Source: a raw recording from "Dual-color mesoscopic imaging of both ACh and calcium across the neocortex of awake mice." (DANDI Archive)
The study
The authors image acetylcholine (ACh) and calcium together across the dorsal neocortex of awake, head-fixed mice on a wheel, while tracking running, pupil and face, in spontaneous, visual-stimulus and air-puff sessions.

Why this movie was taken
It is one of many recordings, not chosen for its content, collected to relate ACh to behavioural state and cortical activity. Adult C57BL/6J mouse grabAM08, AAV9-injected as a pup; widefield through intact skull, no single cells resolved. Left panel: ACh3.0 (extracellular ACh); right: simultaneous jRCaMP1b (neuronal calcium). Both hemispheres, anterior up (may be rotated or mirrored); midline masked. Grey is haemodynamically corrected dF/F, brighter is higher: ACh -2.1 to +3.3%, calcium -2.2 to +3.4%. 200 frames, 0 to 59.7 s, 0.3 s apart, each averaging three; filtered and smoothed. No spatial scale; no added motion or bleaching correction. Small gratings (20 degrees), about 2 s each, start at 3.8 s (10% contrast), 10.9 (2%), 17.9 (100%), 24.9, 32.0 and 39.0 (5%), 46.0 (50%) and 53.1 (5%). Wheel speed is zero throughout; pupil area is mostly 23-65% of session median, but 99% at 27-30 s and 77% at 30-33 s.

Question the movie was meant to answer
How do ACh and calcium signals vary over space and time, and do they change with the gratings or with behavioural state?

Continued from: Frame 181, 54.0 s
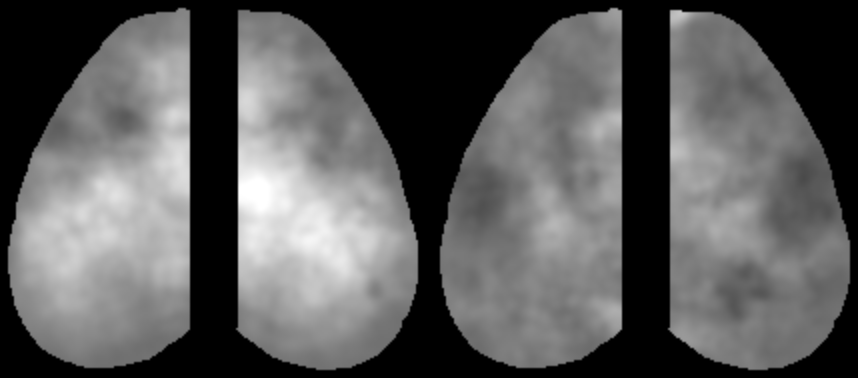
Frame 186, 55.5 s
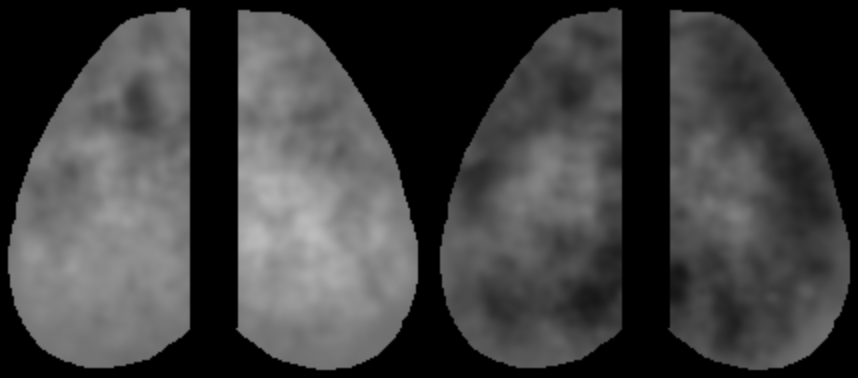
Neurons slip back into a patchy quiet state as the ACh pulse drains away. By 54.3 s calcium falls in paired lateral patches, already slightly low at 54.0 s, and beside the posterior midline (probably retrosplenial). Frontal cortex is relatively spared until 55.2 s. By 55.5 s frontal, lateral and posterior neurons are also quiet, while central cortex stays closest to baseline.

ACh loses its peak within 0.3 s on both sides, then fades more slowly and in parallel, lasting longest in central-to-posterior cortex of the hemisphere with the stronger signal. Falling release, cholinesterase and slow unbinding from ACh3.0 could all shape this tail. The 33.9 s pulse was also followed by lateral and posteromedial lows in both hemispheres, so ACh may favour such quieting. A shared network rhythm that passes through the same areas could also produce the repeat, since lateral calcium was already falling as ACh peaked.

The 5% grating ends near 55.1 s without a distinct visual-cortex response; the later posterior low is part of a wider decline.

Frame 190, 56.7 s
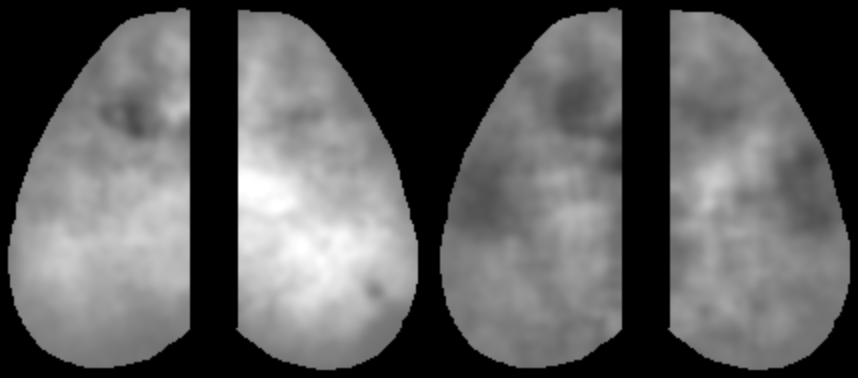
Neurons leave the quiet phase in stages again, and a second ACh surge, about as large as the first, accompanies the frontal activation. The silence first spreads into central cortex, which had been spared, with medial calcium deepest at 55.8-56.1 s. Anterolateral frontal cortex starts rising at 56.1 s and peaks in both hemispheres at 56.4 s. By 56.7 s it has faded and central activity has recovered, more in one hemisphere, while paired lateral patches stay low.

ACh changes little until 56.4 s, when it rises modestly on both sides. By 56.7 s it reaches the display ceiling across central-to-posterior cortex of the hemisphere that peaked earlier, with a weaker rise opposite and a small frontal low persisting there. The ACh rise thus follows the start of the frontal bout, so ACh did not visibly trigger it. Facial movement could engage both systems, as whisking does in cholinergic axons in other work (PMC10238096), but the stronger frontal bouts at 27.0 and 47.1 s brought no such surge. No grating is on. Blood volume falling after the silence could contribute, and the side difference may reflect sensor signal as much as release.

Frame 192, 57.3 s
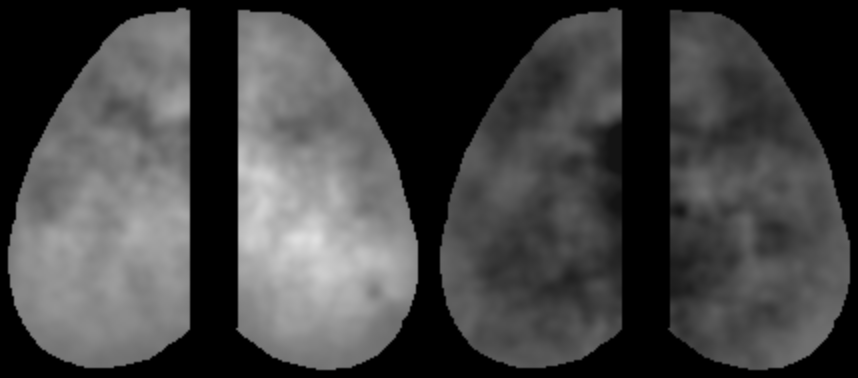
Neurons in both hemispheres fall into another shared quiet phase just after the ACh surge crests, so the recovery at 56.7 s was again short. By 57.0 s calcium has dropped beside the midline, mainly in the hemisphere with the weaker ACh rise, while the paired lateral lows fill in. By 57.3 s nearly all cortex is below baseline. The low reaches the display floor in medial frontal-to-central cortex of that same hemisphere, and is also deep in anterolateral frontal cortex and posteromedially on both sides, probably in retrosplenial cortex.

ACh fades more slowly, staying broadly raised and highest in central-to-posterior cortex of the hemisphere that surged, as release slackens and the transmitter is cleared. Quieting has now followed the ACh peaks at 20.4, 33.9, 36.3, 54.0 and 56.7 s within about 1.5 s, so muscarinic suppression or recruited inhibition may contribute. However, silence is also deep where ACh rose least, including anterolateral frontal cortex, and other silences came with low ACh, which favours a shared network down-phase. No grating is on. Large midline vessels could exaggerate the medial calcium low.

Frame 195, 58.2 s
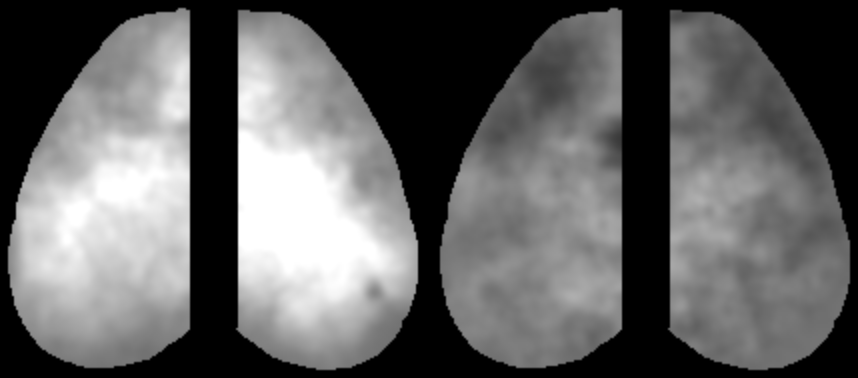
Basal forebrain axons probably release the broadest ACh pulse yet, as neurons in both hemispheres leave their quiet phase. ACh fades until 57.6 s and begins to rise at 57.9 s in medial frontal and central cortex, while calcium is at its deepest, about -1.2% across the cortex. By 58.2 s ACh is near 3% in central cortex on both sides, at the display ceiling over much of central-to-posterior cortex in one hemisphere, with medial frontal rises too. Anterolateral frontal cortex rises less, suggesting a regional pattern of release; far posterior cortex also does, but the sensor responds weakly there.

Neurons do not recover steadily: the silence lightens centrally at 57.6 s while posteromedial calcium sinks, then becomes nearly uniform at 57.9 s. By 58.2 s central and posterior calcium is modestly above baseline, with anterolateral frontal cortex still low. The large jumps share the same 0.3 s, so ACh is not simply inverse to firing, but the first ACh rise comes one step earlier, so ACh could help end this silence.

No grating is on, and the wheel is still with a small pupil, so a brief internal arousal fluctuation is plausible. Blood volume falling during the silence could also brighten ACh3.0, and a shared artefact is hard to exclude for so abrupt a joint rise.

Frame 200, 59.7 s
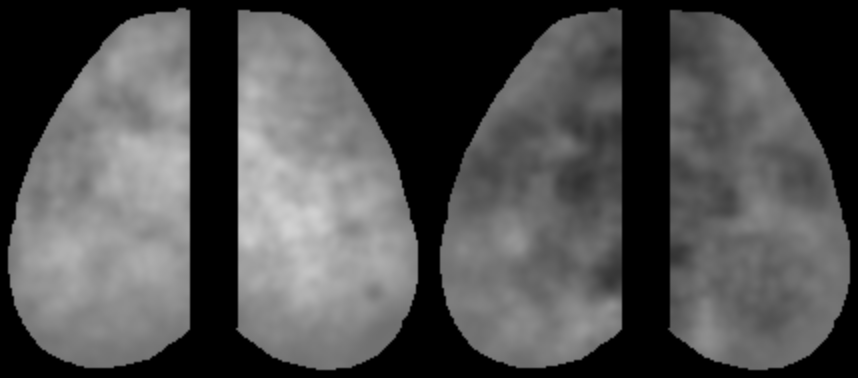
Anterolateral frontal neurons fire in another bilateral bout as the ACh pulse drains away. ACh loses much of its peak within 0.6 s, then holds a plateau. By 59.7 s it is still clearly raised, about 1.5% in central cortex of both hemispheres, as slackening release and cholinesterase bring it down.

Calcium flattens toward baseline at 58.5 s. Anterolateral frontal cortex starts rising at 58.8 s and stays high at 59.1-59.4 s while central and posterior neurons are quiet. By 59.7 s that bout is over, medial frontal-to-central calcium is low, and posterior cortex is partly recovering.

This bout follows the ACh peak, whereas the 56.4 s bout preceded one, so neither order is fixed. ACh stays comparatively low where the bout occurs, so local ACh probably does not drive it; whisking or licking might. Unlike after earlier pulses, no deep silence follows this largest one before the recording ends. With no grating on and the wheel still, internally generated rhythms dominate and no distinct grating response has been identified.

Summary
Basal forebrain axons release ACh across the cortex while thalamic, callosal and local circuits coordinate neuronal firing. Neurons fire in brief, mostly bilateral bouts, including paired lateral patches at 3.6 s and repeated anterolateral frontal bouts, the longest at 25.8-28.5 s and the strongest at 47.1 s. At 12-17 s and 41-52 s both hemispheres cycle together, with pulses often only 0.5-1 s apart (strongest at 15.0, 48.6 and 51.3 s) and silences between (17.7, 42.0, 43.5 and 45.6 s), probably a low-arousal network rhythm. ACh changes more slowly, with lows at 13-17, 23-26, 40-44 and 49-52 s and peaks at 9.0, 20.4, 33.9, 36.3, 54.0, 56.7 and 58.2 s, mostly in central-to-posterior and medial cortex. Its relation to firing is weakly inverse overall but reverses: frame-to-frame changes oppose each other at 10-20 and 46-51 s and agree at 56-60 s. The low ACh follows posteromedial firing by about 1.2 s, as lagging blood flow would, so residual haemodynamics remain a real alternative; in other work they account for part of the ACh3.0 signal (PMC12119086).

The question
Partly answered. The movie shows that ACh and calcium vary regionally and differently: calcium is high on both sides at 48.0 s with ACh low, and ACh surges at 54.0 s with only modest medial calcium. None of the eight gratings evokes a distinct visual-cortex response, but this is weak evidence: the same comparison also found no clear response to 20-50% gratings in another mouse, so small single-trial responses would be missed among large spontaneous activity. Behavioural state is barely tested, because the mouse never runs. At the one clear pupil dilation (27-30 s) frontal neurons are strongly active but ACh returns only to about baseline, and the largest ACh pulses (54.0-58.2 s) occur with a small pupil. Over 3 s averages central ACh is unrelated to pupil size here, whereas in an air-puff recording of this mouse, with larger pupil changes, they rise and fall together.

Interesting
1. ACh rises and falls together in both hemispheres, but swings about 1.3 times as far in one, while calcium swings equally. Most regions show the same bias in this mouse's other recordings, so uneven sensor expression or optics probably explains most of it, although some peaks (9.0, 20.4 and 36.3 s) are even. Fairly sure of the pattern, moderately of the cause. Test: image cholinergic axons on both sides and use an ACh-insensitive sensor.

2. Anterolateral frontal neurons fire in bilateral bouts (near 6.0-6.6, 7.8, 9.9, 20.1, 25.8-28.5, 35.4, 45.9, 47.1, 56.4 and 58.8-59.4 s), while the strongest ACh pulses (33.9 and 54.0-58.2 s) are weak in this region. The sensor works there, because it swings as strongly as central cortex when this mouse runs. A recurring orofacial motor network could act without local ACh rises. Fairly sure of the bouts, unsure of the behaviour. Test: align them with face video and silence the area.

3. Quieting follows several ACh peaks (20.4, 33.9, 36.3, 54.0 and 56.7 s), but not the largest (58.2 s), and silences at 42.0, 43.5 and 45.6 s come with low ACh. ACh may favour down-phases, or both may follow a shared rhythm. Low confidence. Test: lagged correlation across sessions, then optogenetic ACh release with muscarinic blockade.

